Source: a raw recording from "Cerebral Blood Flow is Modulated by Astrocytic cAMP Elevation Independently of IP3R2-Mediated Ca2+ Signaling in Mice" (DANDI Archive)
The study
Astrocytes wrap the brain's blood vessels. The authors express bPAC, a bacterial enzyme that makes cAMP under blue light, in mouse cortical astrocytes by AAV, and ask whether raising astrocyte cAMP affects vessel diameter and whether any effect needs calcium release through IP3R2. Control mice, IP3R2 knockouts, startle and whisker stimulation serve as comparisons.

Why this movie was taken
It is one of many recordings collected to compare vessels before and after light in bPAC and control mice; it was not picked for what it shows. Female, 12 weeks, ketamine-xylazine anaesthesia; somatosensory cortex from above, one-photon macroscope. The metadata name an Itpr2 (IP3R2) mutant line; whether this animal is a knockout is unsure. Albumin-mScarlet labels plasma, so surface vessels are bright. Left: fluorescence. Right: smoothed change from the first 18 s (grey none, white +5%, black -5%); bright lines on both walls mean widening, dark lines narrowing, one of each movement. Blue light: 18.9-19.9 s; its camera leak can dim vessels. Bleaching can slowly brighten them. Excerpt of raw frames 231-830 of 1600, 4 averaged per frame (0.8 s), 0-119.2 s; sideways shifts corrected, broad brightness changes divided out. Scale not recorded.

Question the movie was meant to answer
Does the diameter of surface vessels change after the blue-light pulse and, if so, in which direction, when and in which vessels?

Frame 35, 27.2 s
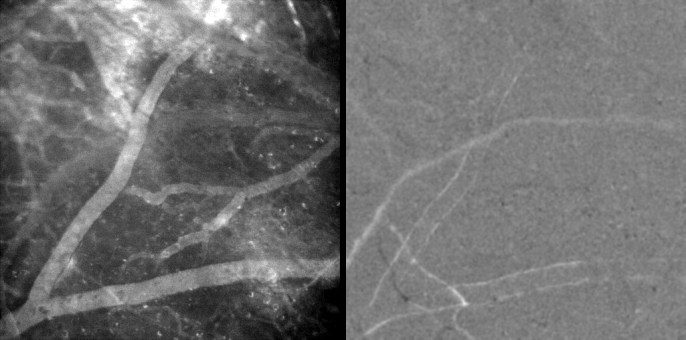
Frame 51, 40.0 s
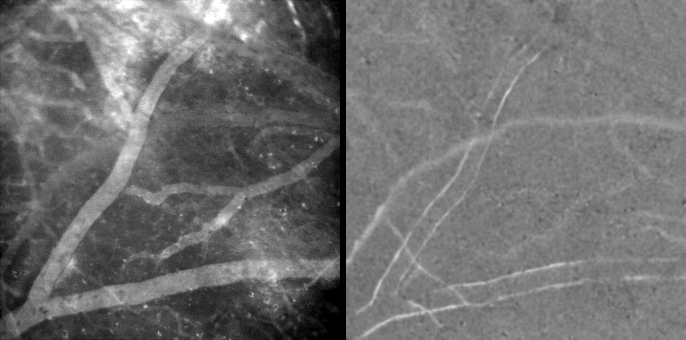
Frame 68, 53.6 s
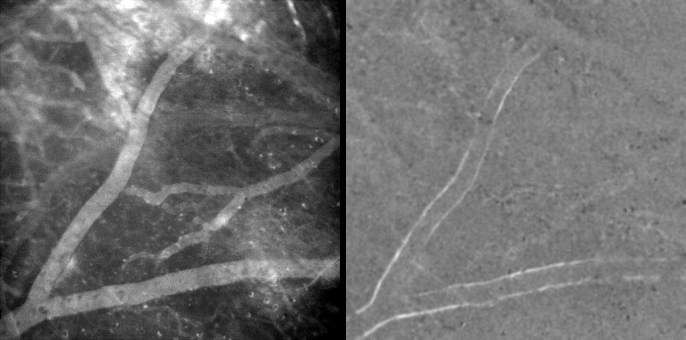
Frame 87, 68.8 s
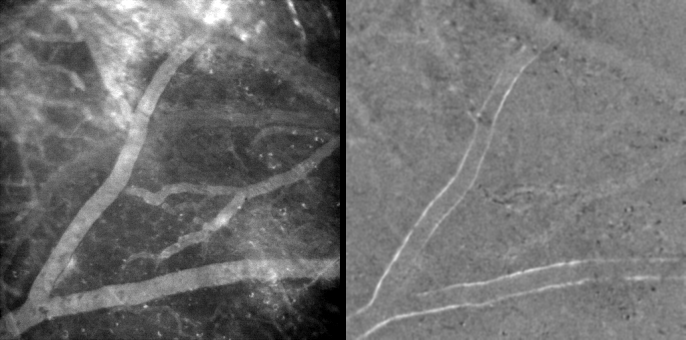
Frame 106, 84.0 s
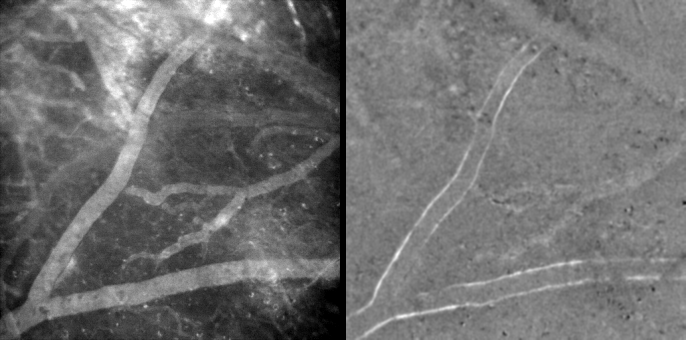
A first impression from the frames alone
One-second light pulse is followed after 4-5 s by a dilation of both trunks that lasts to the end. Seen: paired bright wall lines appear at 24.0-24.8 s. Per the notes' measurements the trunks are about 5% wider by 29 s, 7-8% at 77-86 s and still about 4% wider at 119.2 s, against a pre-light swing of 1-1.5%. Established: cAMP in neurons falls within tens of seconds after a brief bPAC flash, whereas downstream PKA activity can last minutes. Inference: if astrocytes cause this, a slow step after cAMP must hold smooth muscle relaxed. If the animal is an IP3R2 knockout, a dilation this large would suggest that step can work without IP3R2 calcium release. The notes report that a second recording of this mouse gave only small changes, so the cause is open.

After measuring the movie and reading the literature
Brain surface vessels widen after brief blue light
After one second of blue light meant to raise a signalling molecule (cAMP) in astrocytes, two joined brain-surface vessels in one anaesthetised mouse widened by about 5% within ten seconds and were still wider, unevenly, 100 seconds later, but whether the light caused this is not settled.

What cannot be shown comes first: nothing here tests whether the light, astrocytes or a slow step after cAMP caused the dilation. Each recording has one pulse and 18.9 s of baseline, and the animal's zygosity and bPAC expression are not recorded.

What is seen is solid. Both wide, joined trunks widen, to about +5% by 29 s, +7% at 77-86 s and +3.6% at the end, against a pre-light SD of 0.65%. A second width measure agrees. The rise leaves the pre-light range 5-6.5 s after the light ends, and the two trunks track each other (r = 0.99). Position, sharpness and edge blur barely change, and frame averaging can blur the onset by no more than 0.8 s.

Three details differ from the first reader's account. The late phase is uneven, between +1.9% and +7.7% in the last minute. A small upward drift preceded the light; carried forward, it is too small for the early rise (+1.3% against +4.5% at 30 s) but could cover the late tail. And vessels differ: a side vessel widens late, and a dim vessel crossing the trunks brightens at about 25 s and fades by 48 s while the trunks stay wide.

Across the files opened, prompt dilation occurs in 2 of 4 bPAC recordings (2 of 3 mice) and in 0 of 2 controls (0 of 8 vessels), although the fit recovers a 5% widening injected into control vessels. That favours the bPAC pulse as trigger, at about 55%, but five mice cannot prove it. Against it, another field of the same mouse hardly responds and a third bPAC mouse narrows. Persistence to the end is rarer still: 3 of 14 bPAC vessels, two of them these trunks. Slow vasomotion remains the main rival. Direct photodilation is known in naive mice but did not appear in these controls.

If the tail is real, a slow step is plausible, since in neurons cAMP decays in seconds while PKA activity lasts about ten minutes. Slow filling of veins would do as well; vessel type is unresolved.

The paper's title already says that astrocytic cAMP modulates blood flow independently of IP3R2 calcium; the article could not be read. The nearest paper opened, with the same plasma label, found only a short dilation equal to controls after astrocyte Gq activation in awake mice. This is a sound single example of the effect the recording was made to show, with an unproven tail.

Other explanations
1. Spontaneous slow vasomotion or state drift under ketamine-xylazine: about 33%, higher for the late tail. For: pre-light drift here; last-minute wander of 5.8%; bPAC 144 swings +2% to -6%. Against: time-locking, 7 SD, quiet controls (2 mice only).
2. Direct photodilation of vessel muscle: about 9%. For: known in naive mice at about 0.5 mJ, raised for ketamine-xylazine mice. Against: no prompt dilation in 8 vessels of 2 controls; veins unaffected in that report. Light energy is not in the record.
3. Trunks are veins filling behind an arterial dilation: a variant of either explanation above, about even odds. For: dim crossing vessel starts at the same time and ends first. Against: 5% in about 5 s with fast shared fluctuations, unlike the slow side vessel. Vessel type is unresolved.
4. Focus, brightness or processing artefact: under 3%. Averaging 4 raw frames only blurs onset by up to 0.8 s; background division and resizing changed no control width by 5% and preserve an injected one. The excerpt matters more: only 18.9 s of baseline is in it, so a longer slow cycle cannot be excluded.

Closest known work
Source paper, Vittani et al. 2024: not opened (not in PMC); its title gives the general effect.
Nearest paper opened: PMC10487464 (passages read). Same: plasma label, thinned skull, one-photon macroscope, blue LED. Differs: astrocyte Gq/calcium not cAMP, awake, and a roughly 10 s dilation equal to controls. What is left beyond it is a longer dilation after cAMP in 2 of 4 recordings, which the source title already covers in kind.
PMC5290324 (passages read): blue light alone dilates arterioles in naive mice, veins unchanged.
PMC8522238 (passages read): after brief PAC flashes in neurons cAMP falls within a minute, PKA lasts about 10 min; no vessels.
PMC9780254 (passages read): astrocytes sustain late hyperaemia through Ca2+ and EETs, sensory drive.
PMC6981284 (passages read): astrocyte cAMP kinetics with noradrenaline; the passages read contain no vessel diameter measurement.

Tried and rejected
- Focus, drift and bleaching as the cause of the wall lines: rejected; a second width method agrees on both trunks.
- Insensitive fit in controls: rejected by recovery of an injected 5%.
- Pre-light drift as the cause of the early rise: rejected for 28-32 s, not for the tail.
- Duplicate or spliced frames: none.
- Trunks as passive followers of the dim vessel: onset matches, but they widen further after it ends; unsettled.
- Top-right vessel in movie 198: unstable fit, discarded. Widest vessel in 155: the two methods disagree.
- Source paper in PMC: three searches failed. Delayed venous dilation: two searches gave nothing usable.

